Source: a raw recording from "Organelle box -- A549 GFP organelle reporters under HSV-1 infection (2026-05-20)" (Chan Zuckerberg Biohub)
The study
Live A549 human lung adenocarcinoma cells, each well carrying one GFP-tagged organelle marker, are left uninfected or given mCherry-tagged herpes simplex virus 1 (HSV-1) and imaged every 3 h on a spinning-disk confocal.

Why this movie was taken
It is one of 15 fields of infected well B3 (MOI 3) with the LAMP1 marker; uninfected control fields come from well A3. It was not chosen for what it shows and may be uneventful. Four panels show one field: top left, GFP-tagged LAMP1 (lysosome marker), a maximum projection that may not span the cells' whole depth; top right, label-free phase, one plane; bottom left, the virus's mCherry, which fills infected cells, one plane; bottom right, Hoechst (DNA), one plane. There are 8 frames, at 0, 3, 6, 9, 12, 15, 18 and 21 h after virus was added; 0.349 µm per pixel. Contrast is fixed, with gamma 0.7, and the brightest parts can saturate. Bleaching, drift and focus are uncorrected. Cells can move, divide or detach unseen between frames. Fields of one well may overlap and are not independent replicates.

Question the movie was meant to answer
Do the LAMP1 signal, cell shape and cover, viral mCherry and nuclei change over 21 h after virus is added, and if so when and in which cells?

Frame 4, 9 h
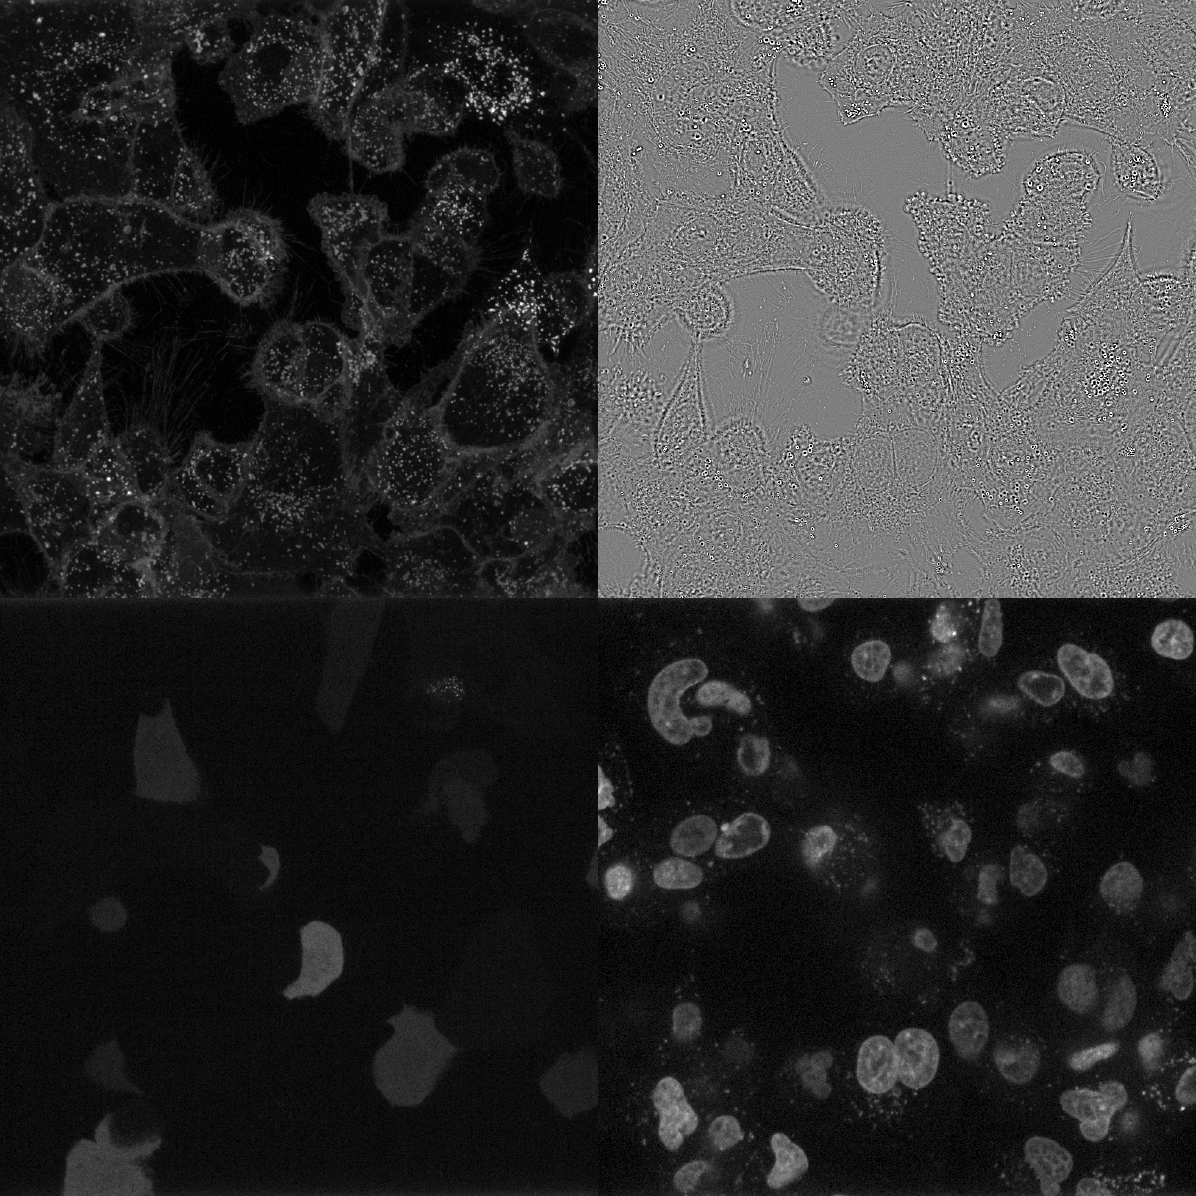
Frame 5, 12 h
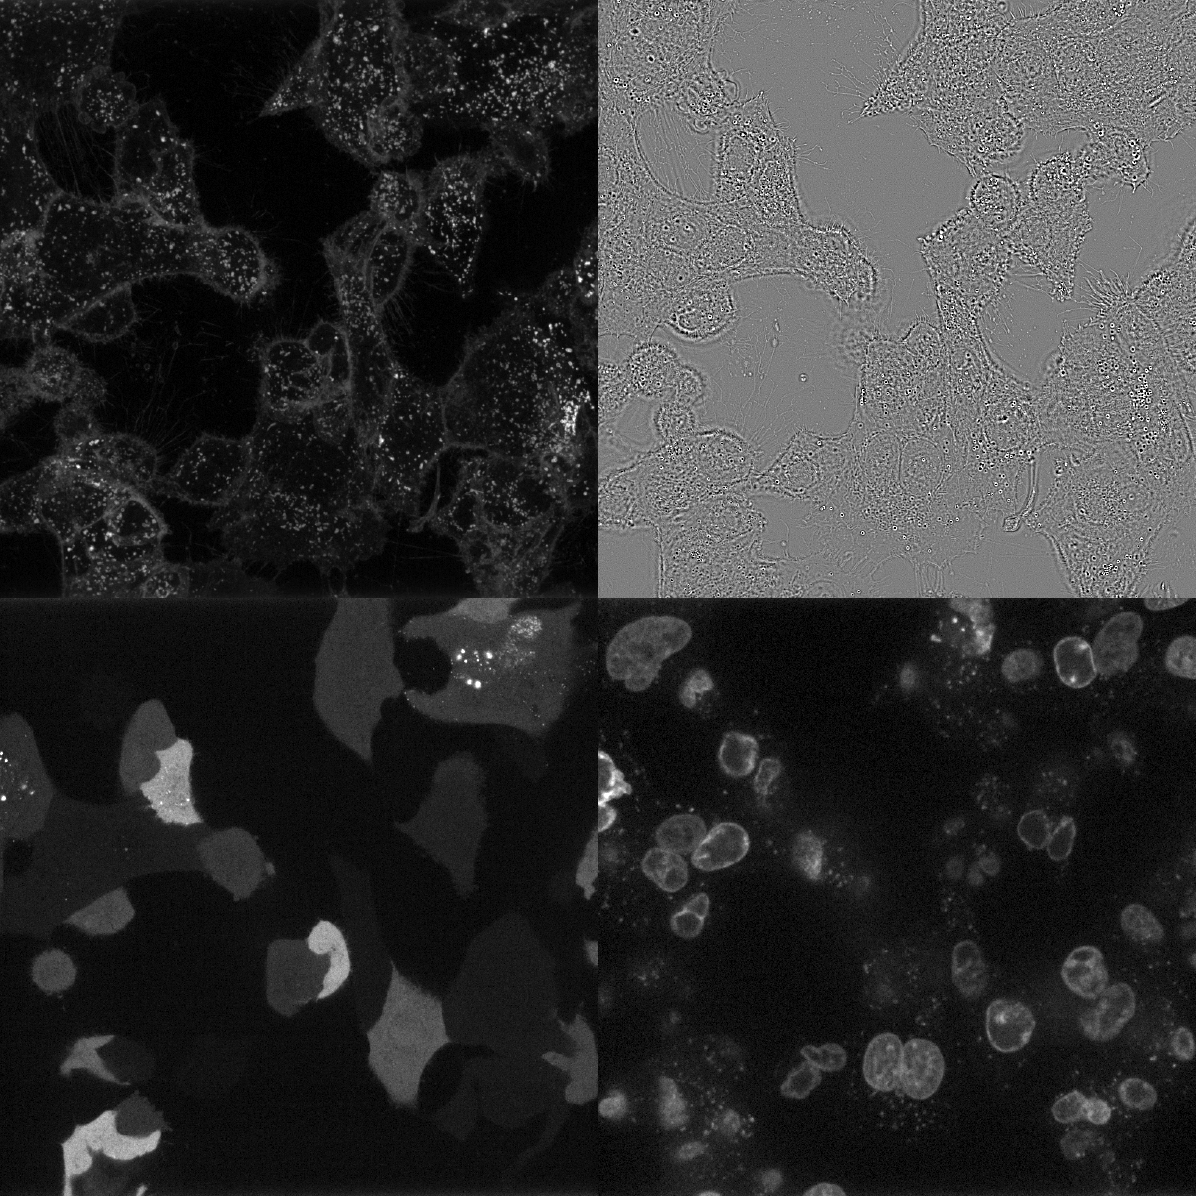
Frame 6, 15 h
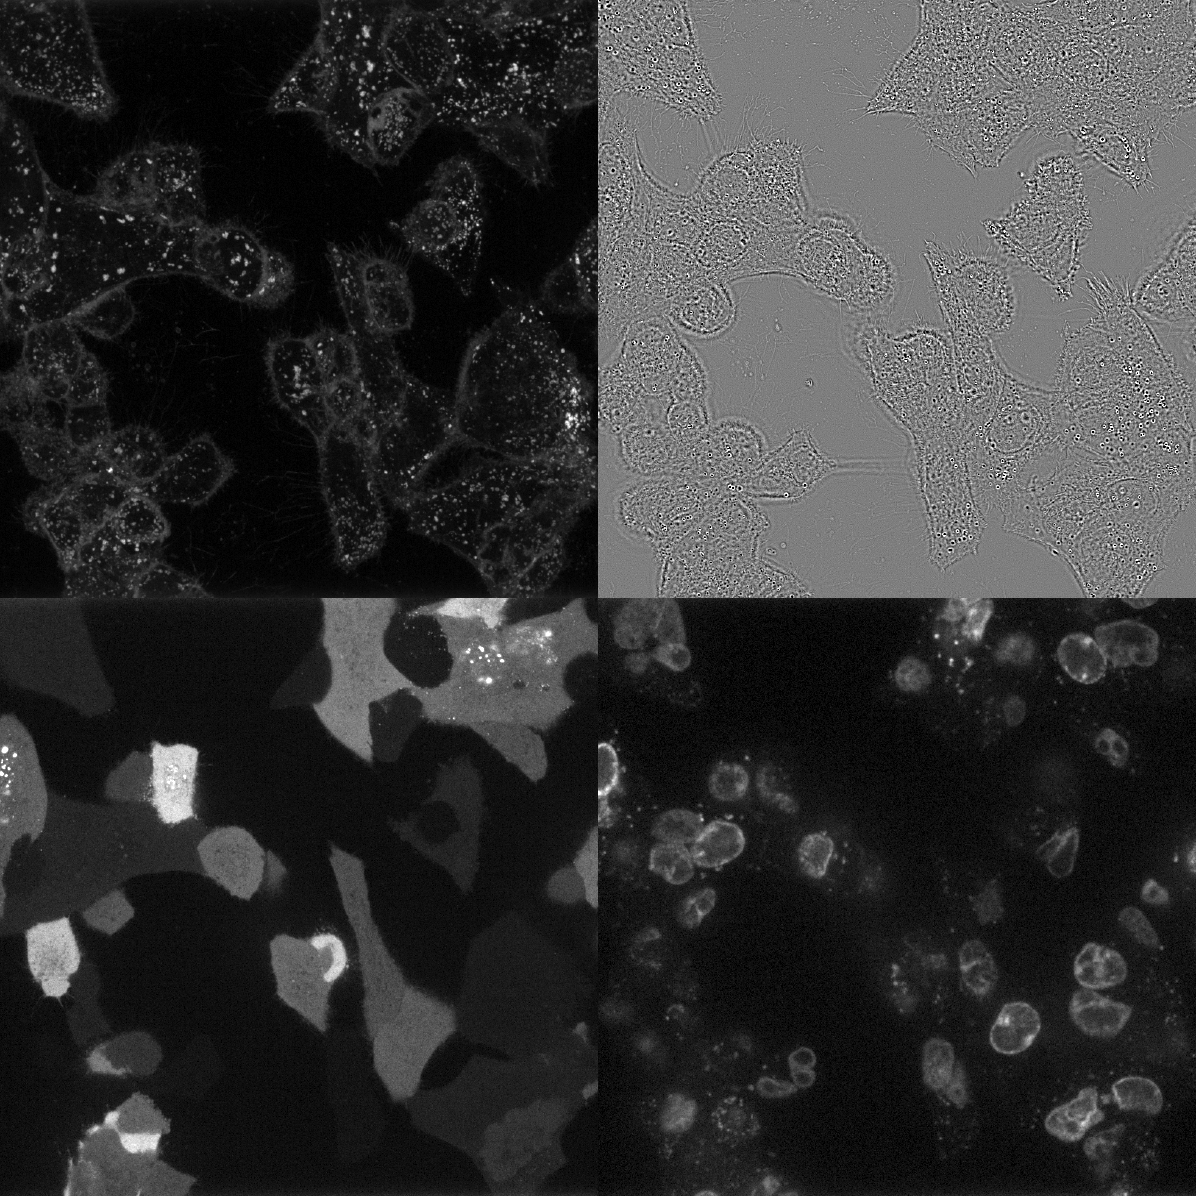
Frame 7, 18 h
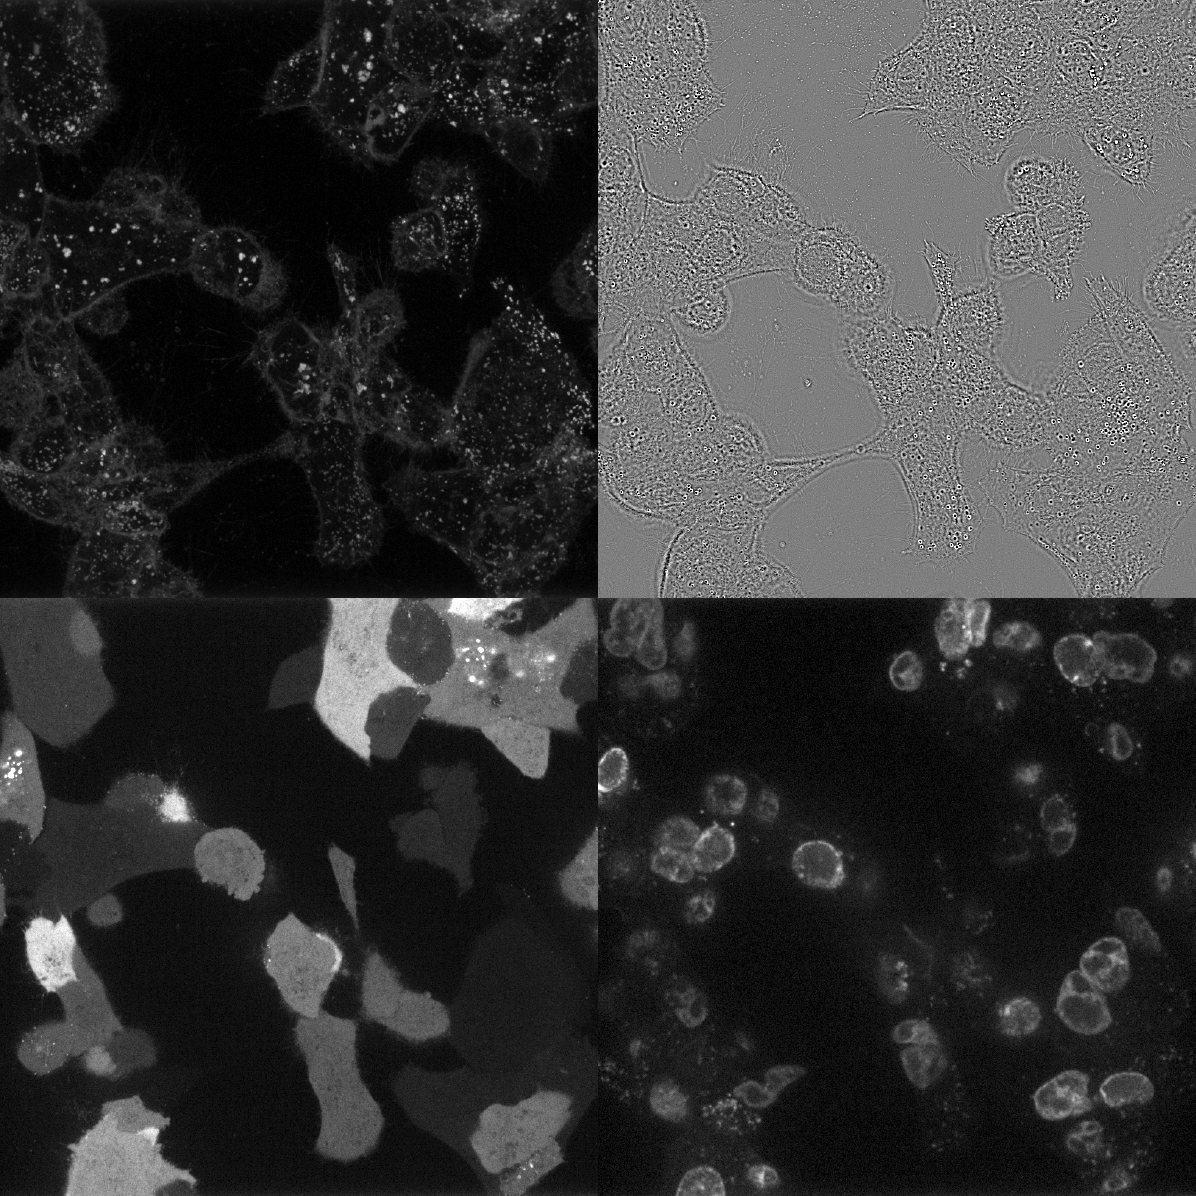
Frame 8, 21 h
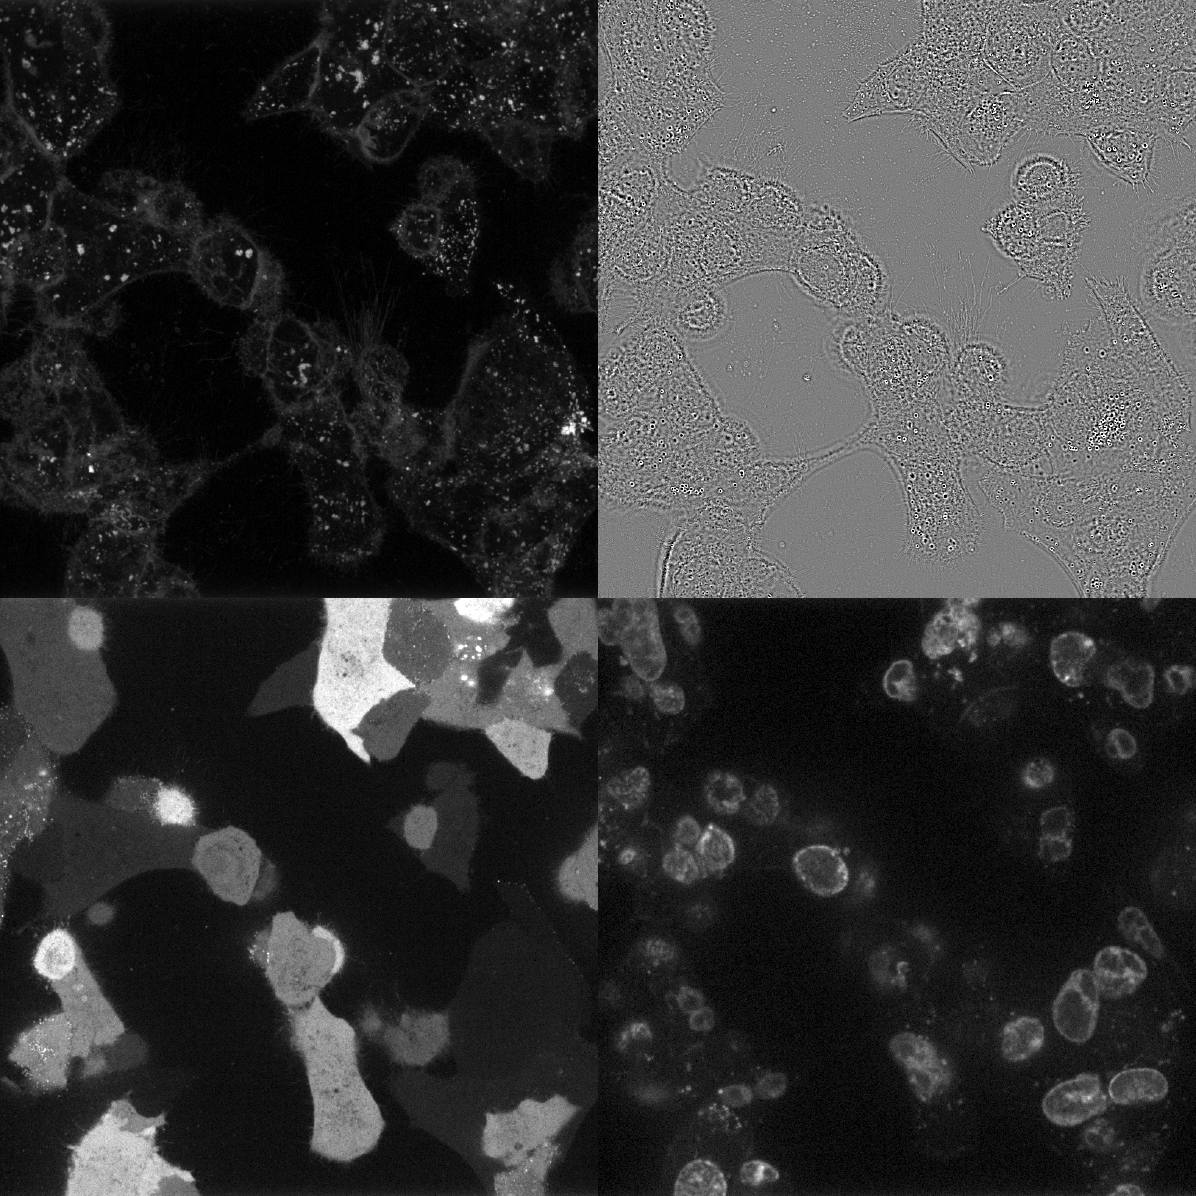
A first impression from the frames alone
MCherry appears as specks before the cell fills, then becomes a few large persistent foci. Frames: at 9 h a cluster of fine mCherry specks lies over a rimmed nucleus while the surrounding cytoplasm is barely positive. By 12 h the cell is filled and holds several much larger, brighter foci, with a finer cluster beside them. Both persist to 21 h. Much brighter neighbours have no foci, so expression level alone does not produce them. Knowledge: HSV-1 builds nuclear replication and capsid-assembly compartments, and a freely diffusing reporter should not form foci. Inference: part of the reporter may be bound to a viral or nuclear structure that coarsens by fusion. Reporter aggregates, autofluorescent lysosomes, or two overlapping cells could look the same.

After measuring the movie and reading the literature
Viral red marker clumps inside a few nuclei
In one herpes-infected cell the virus's red marker appeared as tiny dots inside the nucleus before the cell filled, then as fewer, brighter clumps that stayed to the end; similar lasting clumps formed in one other nucleus, and their cause, perhaps marker attached to a sticky viral protein, is untested.

What cannot be tested comes first: the record does not name the mCherry construct, and there is no depth, capsid or replication label. The cause of these foci is therefore inferred.

What is seen is narrow but clear. Most infected cells fill evenly with mCherry. In one nucleus in the upper right, 23 fine specks lie inside the DNA outline at 9 h, when the cytoplasm is barely above background; moving the outline never captures all 23. By 12 h the cell has filled and the nucleus holds about 15 strong foci, which remain to 21 h as 13. A second nucleus at the left edge has similar strong foci at 12-18 h. Two more have finer or weaker ones. That is 4 against about 48 mCherry-positive nuclei in this field, and only one shows the full sequence.

It does not repeat well. None of three other infected movies shows the sequence. Two have weak candidates, one of which coincides with LAMP1 more than chance allows, and the other is gone by 18 h. Neither of two uninfected movies has any.

For this nucleus, lysosomes are unlikely. LAMP1 at the foci was raised at 12 h, but within what rotated or random patterns give (P about 0.2), and not raised at other times. DNA-dye bleed-through is also unlikely, as Hoechst is lower at the foci. Brighter neighbours lack foci, so expression level alone is not the cause.

'Coarsening by fusion' is not shown. Strong foci are fewer than specks, but summed signal rises about tenfold from 9 to 12 h, so material is added. Individual specks cannot be matched across that gap; the pattern is matched only from 15 to 18 h and narrowly to 21 h. Two large foci sit at the nuclear rim, and some specks in the area lie outside the nucleus.

The best reading is mCherry bound to a viral nuclear structural protein. Herpesviruses with a fluorescent VP26 capsid protein make tiny flecks and larger nuclear aggregates at these times (PMC3432071; PMC4664988), but in most cells, not a few. A mixed or recombined stock could reconcile the two; plain reporter aggregation or replication compartments (PMC8123221) remain possible. Late dots on bare areas in two fields might be tagged particles or debris, and two other fields show no such rise.

This is a rare, real pattern of a known kind. Identifying the construct, sequencing the stock, or staining VP5 and ICP8 would settle it.

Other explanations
(1) Self-aggregation of a free reporter, or capture in other nuclear bodies of a stressed nucleus, about 25%. For: few, compact, growing foci in a small minority of cells. Against: specks appear when mCherry is low, while the brightest cells lack them. (2) Recruitment to replication compartments, about 15%. For: these are nuclear and become fewer and larger at 6-9 h. Against: those enlarge and lose roundness; these stay small to 21 h. No ICP8 or ICP4 label, so not excluded. (3) Lysosomal autofluorescence or bleed-through, under 5% for this nucleus: LAMP1 at foci is within chance at all five times. The test works, since it detects a lysosome-like cluster in B_3_5 at 9 h (P 0.015 and below 0.02, though only 2 specks passed) and flags the B_3_11 candidate. (4) A cell, debris or invagination above, below or at the rim of the nucleus, about 10%: single plane; 23 of 23 confined at 9 h argues against, the rim foci argue for. (5) Surface or cytoplasmic specks: true for many others in the field, including some inside the analysed box.

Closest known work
NEAREST: PMC3432071 (opened). HSV-1 with fluorescent VP26 gives nuclear flecks and large aggregates; with one GFP fusion in Vero cells, 25% of nuclei had aggregates at 6 h and 70% by 10 h. Same: small specks and larger nuclear foci at similar times. Differs: fixed cells, known VP26 tag, aggregates in most cells, no evenly filled majority. LEFT AS NEW: only that one A549 nucleus, in a culture where the reporter is otherwise even, was followed live from specks to lasting foci; mechanism unknown. PMC4664988 (opened): review plus PRV VP26-fusion palette including mCherry; treats 'assemblons' as dead-end capsid-protein aggregates and warns of recombination of fluorescent inserts. Differs: PRV, designed fusions. PMC8123221 (opened): live HSV-1 replication compartments labelled with EYFP-ICP4 coalesce at 6-9 h. Differs: early viral protein tagged, bodies enlarge and lose roundness. PMC7948757 (opened): eYFP-VP26/gM-mCherry virus at MOI 3, time-lapse; mCherry there is on an envelope protein. PMC12716837 (not opened, abstract only): eYFP-VP26 and gM-mCherry viruses imaged by cryoSIM and X-ray tomography.

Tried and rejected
Field-wide absolute spot counts were rejected: they rise with brightness and cell edges in every infected field. The automatic count of nuclei with 3 or more spots includes edges, overlaps and lysosomes, so examples were judged by eye. My first ray-traced nucleus outline was faulty at 9 h (14 of 15 specks inside) and was replaced (23 of 23). Half-maximum areas in a check did not rise steadily (median 1.95, 2.31, 1.34, 2.19, 3.17 µm²) and some merge with neighbours, so steady enlargement is not claimed. Fusion from 9 to 12 h is not shown. PROCESSING: mCherry and Hoechst are single planes, not projections or averages, so projection cannot create the foci, but depth is unknown and focus change could alter counts between frames. LAMP1 is a maximum projection, so lysosomes above or below can fall on a nucleus by chance; the rotated and random tests allow for this. Downsizing and gamma 0.7 can merge close specks and change contrast (gamma was inverted); saturation limits late intensities. None of these explains absence in controls under the same contrast.

